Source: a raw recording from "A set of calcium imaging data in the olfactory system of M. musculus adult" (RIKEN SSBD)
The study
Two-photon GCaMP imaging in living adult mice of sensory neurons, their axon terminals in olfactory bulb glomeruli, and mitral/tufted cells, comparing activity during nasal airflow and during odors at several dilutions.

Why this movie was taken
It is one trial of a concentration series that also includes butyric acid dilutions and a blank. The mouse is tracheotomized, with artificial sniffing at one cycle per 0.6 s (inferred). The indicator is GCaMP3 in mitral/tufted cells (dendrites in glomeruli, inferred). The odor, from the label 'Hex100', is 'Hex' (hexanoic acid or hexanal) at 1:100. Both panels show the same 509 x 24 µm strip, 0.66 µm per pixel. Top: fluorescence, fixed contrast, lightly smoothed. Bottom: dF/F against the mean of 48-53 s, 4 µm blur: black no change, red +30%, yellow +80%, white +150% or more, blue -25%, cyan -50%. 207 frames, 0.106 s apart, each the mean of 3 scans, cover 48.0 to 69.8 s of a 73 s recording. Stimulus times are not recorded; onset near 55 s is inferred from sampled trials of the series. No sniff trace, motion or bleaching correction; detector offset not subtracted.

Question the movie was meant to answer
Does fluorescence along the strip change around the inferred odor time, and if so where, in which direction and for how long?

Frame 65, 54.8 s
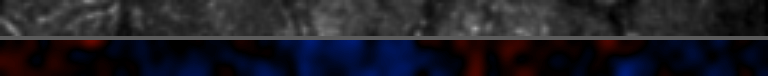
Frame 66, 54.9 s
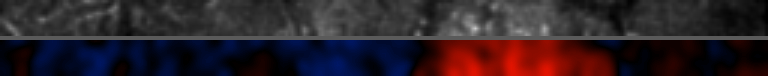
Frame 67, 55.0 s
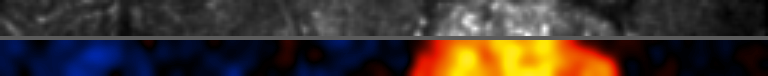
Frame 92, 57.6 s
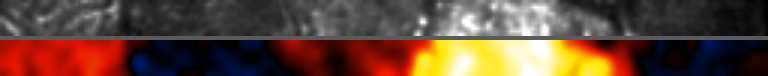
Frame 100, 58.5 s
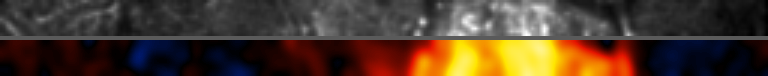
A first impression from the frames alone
Odor removes the sniff rhythm from a glomerular region that shows no odor rise, and calcium there jumps when the odor response collapses. By the notes' measurements, this neuropil swings about 1.5% either side of its mean before odor, has no measurable rhythm for about 6 s of odor, jumps to about 11-12% above baseline at 61.5-61.7 s, then cycles at about twice its earlier size. The sheets agree: this stretch is flat and near baseline during odor and raised from 61.5 s. The notes report the same loss and jump in three butyric acid trials and a kept rhythm in the blank. Movement paced by the sniff should have continued, so much of the rhythm is probably neural. The candidate (inference) is lateral inhibition that gates airflow-driven input, shown as lost modulation rather than a fall in level, followed by disinhibition.

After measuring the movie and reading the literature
Odor flattens a sniff-paced region, which then rebounds
In four of four odor trials from one mouse, a dim stretch of the olfactory bulb that normally flickers with each artificial sniff went flat during the odor, then brightened and flickered again for seconds afterwards; the cause was not tested, and a no-odor trial showed a weaker version.

Cause first: no blocker, sniff trace, sensory-terminal imaging or calcium-independent channel exists in this record, so every mechanism below is inferred, and the no-odor control partly shows the same effect.

What is seen is firm. Beyond the flank of the responding core, a dim stretch of dendritic neuropil cycles with each artificial sniff. During odor this rhythm falls to the noise level in 4 of 4 odor trials, with no overlap between 2.6 s windows before and during odor (Hex100: 4.1-5.2% against 0.2-1.2%). Afterwards its level rises 14-18% above baseline and decays over seconds in 4 of 4. The independent dF/F panel agrees for Hex100. Averaging, scaling, clipping and cancellation between patches do not explain it.

In the blank, 1 of 1, the rhythm also drops without overlap (6.4-8.3 to 3.1-5.6%), later and never to zero; level falls about 10% and then overshoots. Weak residual odor or a flow change would both fit.

The biology most consistent with this is suppression of airflow-driven excitation. In Hex100 the peaks vanish while the troughs stay, so part of the reader's contrast between lost modulation and lowered level disappears. Sniffing continued, since other regions cycle in the same frames. In Bua100 the adjacent core is inactive and the effect still occurs, so the inhibition, if that is what it is, need not come from that core. A second non-responding stretch loses about half its rhythm in 3 of 3 trials.

The disinhibition half is weaker. That second stretch shows no comparable rebound. In Bua2700 and Bua8100 the core keeps its level (0.92 to 0.91, 0.92 to 1.03) while the dim region rebounds, and the left end remains above +110%. In Bua2700 the rebound begins before the core falls. Other areas do drop then, but the lag varies from 0 to 0.6 s. An off response of this region's own input is a real alternative. The rhythm's doubling is early and mainly Hex100; late ratios run from 0.88 to 1.57, with 1.24 in the blank. The rhythm returns at an earlier phase in 4 of 4 odor trials, but in Bua8100 this fades.

Focus or tissue shift is less securely excluded than I first wrote: fine-pattern correlation falls to 0.69-0.91 during odor against 0.96 in the blank.

Respiration-locked background, inhibition and OFF responses in this layer are known (PMC3578271). What remains new is their sequence in one M/T neuropil, in one field of one mouse. The probable source paper, Iwata et al. 2017, could not be read and may contain it.

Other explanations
1. Suppression or adaptation of this region's sensory input, with an off response (about 25%). For: in dual imaging, most suppressed M/T calcium came without excitatory glutamate, and in awake mice suppression was about as frequent in glutamate as in calcium (PMC8059884). Against: two odors do it. Not excluded.
2. Changed airflow at the valve (about 15%). For: the blank's partial loss and x 150-270. Against: rhythm at x 0-120 and 320-400 persists or grows in the blank and in Hex100. A local change of flow remains possible.
3. Motion, focus or tissue displacement (about 10%, raised after the recheck). Against: sniff-paced lateral shift is about 0.1 px or less before and after odor. For: fine spatial pattern correlation with baseline falls during odor to 0.91, 0.89, 0.84 and 0.69 (Hex100, Bua2700, Bua8100, Bua100; blank 0.96), and stays 0.87-0.96 afterwards. The same drop could be local activity or lower signal; axial shift cannot be measured.
4. The rebound alone is a delayed odor or residual-odor response, unrelated to the loss (about 25% for that part). For: the varying lag and the non-falling core.
5. Scatter, detector sag or clipping (under 5%). 0.07% of Hex100 region pixels near black; adjacent core inactive in Bua100. Scatter may still mask a small level fall in the Bua2700 and Bua8100 trials.

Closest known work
Nearest opened paper: PMC3578271 (passages): mouse juxtaglomerular cells with respiration-locked background, odor-INHIBITED responses and OFF responses at odor offset. Same: airflow-paced background, inhibition, off rise. Differs: cell bodies, free breathing, INHIBITED and OFF given as separate classes. Left as new: loss of the rhythm followed by rebound in one M/T neuropil.
PMC8059884 (opened): glutamate and M/T calcium suppression compared; sniff coherence falls with concentration, but in responding glomeruli.
PMC6597857 (passages): inhalation-linked suppression in M/T cells under artificial inhalation.
PMC11908152 (passages): M/T glomerular suppression grows with excitation elsewhere; level, not rhythm.
PMC3027679 (passages): airflow alone synchronizes rat M/T units; unit patterns include non-synchronized and null.
PMC7378796 (passages): sniff-locking seen in M/T GCaMP; cites Iwata 2017.
PMC3610170 (passages): in awake mice odor offset can seem to evoke responses when sniff bursts occur; here sniffing is artificial.
PMC7073388, PMC3260228 (passages): respiration-locked calcium; odor coding without rate change. PMC10957668: no search words found.

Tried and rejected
Could processing have made it? Averaging 3 scans per frame (0.106 s) weakens a 1.67 Hz rhythm equally in every epoch, about 5% (inference). Fixed gray scaling, gamma and smoothing do not vary in time, and the separately scaled dF/F panel agrees. The 48-53 s baseline sets zero level, not rhythm. The excerpt ends at 69.8 s, so full decay is not seen in every trial. Averaging over the region could hide opposed phases: 5 um blocks also reach the off-frequency floor (2.1 vs 2.0% in Hex100). The strip is one optical section, so axial shift stays open.
Rejected: clipping (Hex100); core scatter as sole cause (Bua100); global loss of sniffing.
Rejected from the reader's account or my own first draft: a clean blank; 'no fall in level' in Hex100; general doubling of the rhythm; rebound triggered by core collapse in general; near-certain exclusion of focus change.

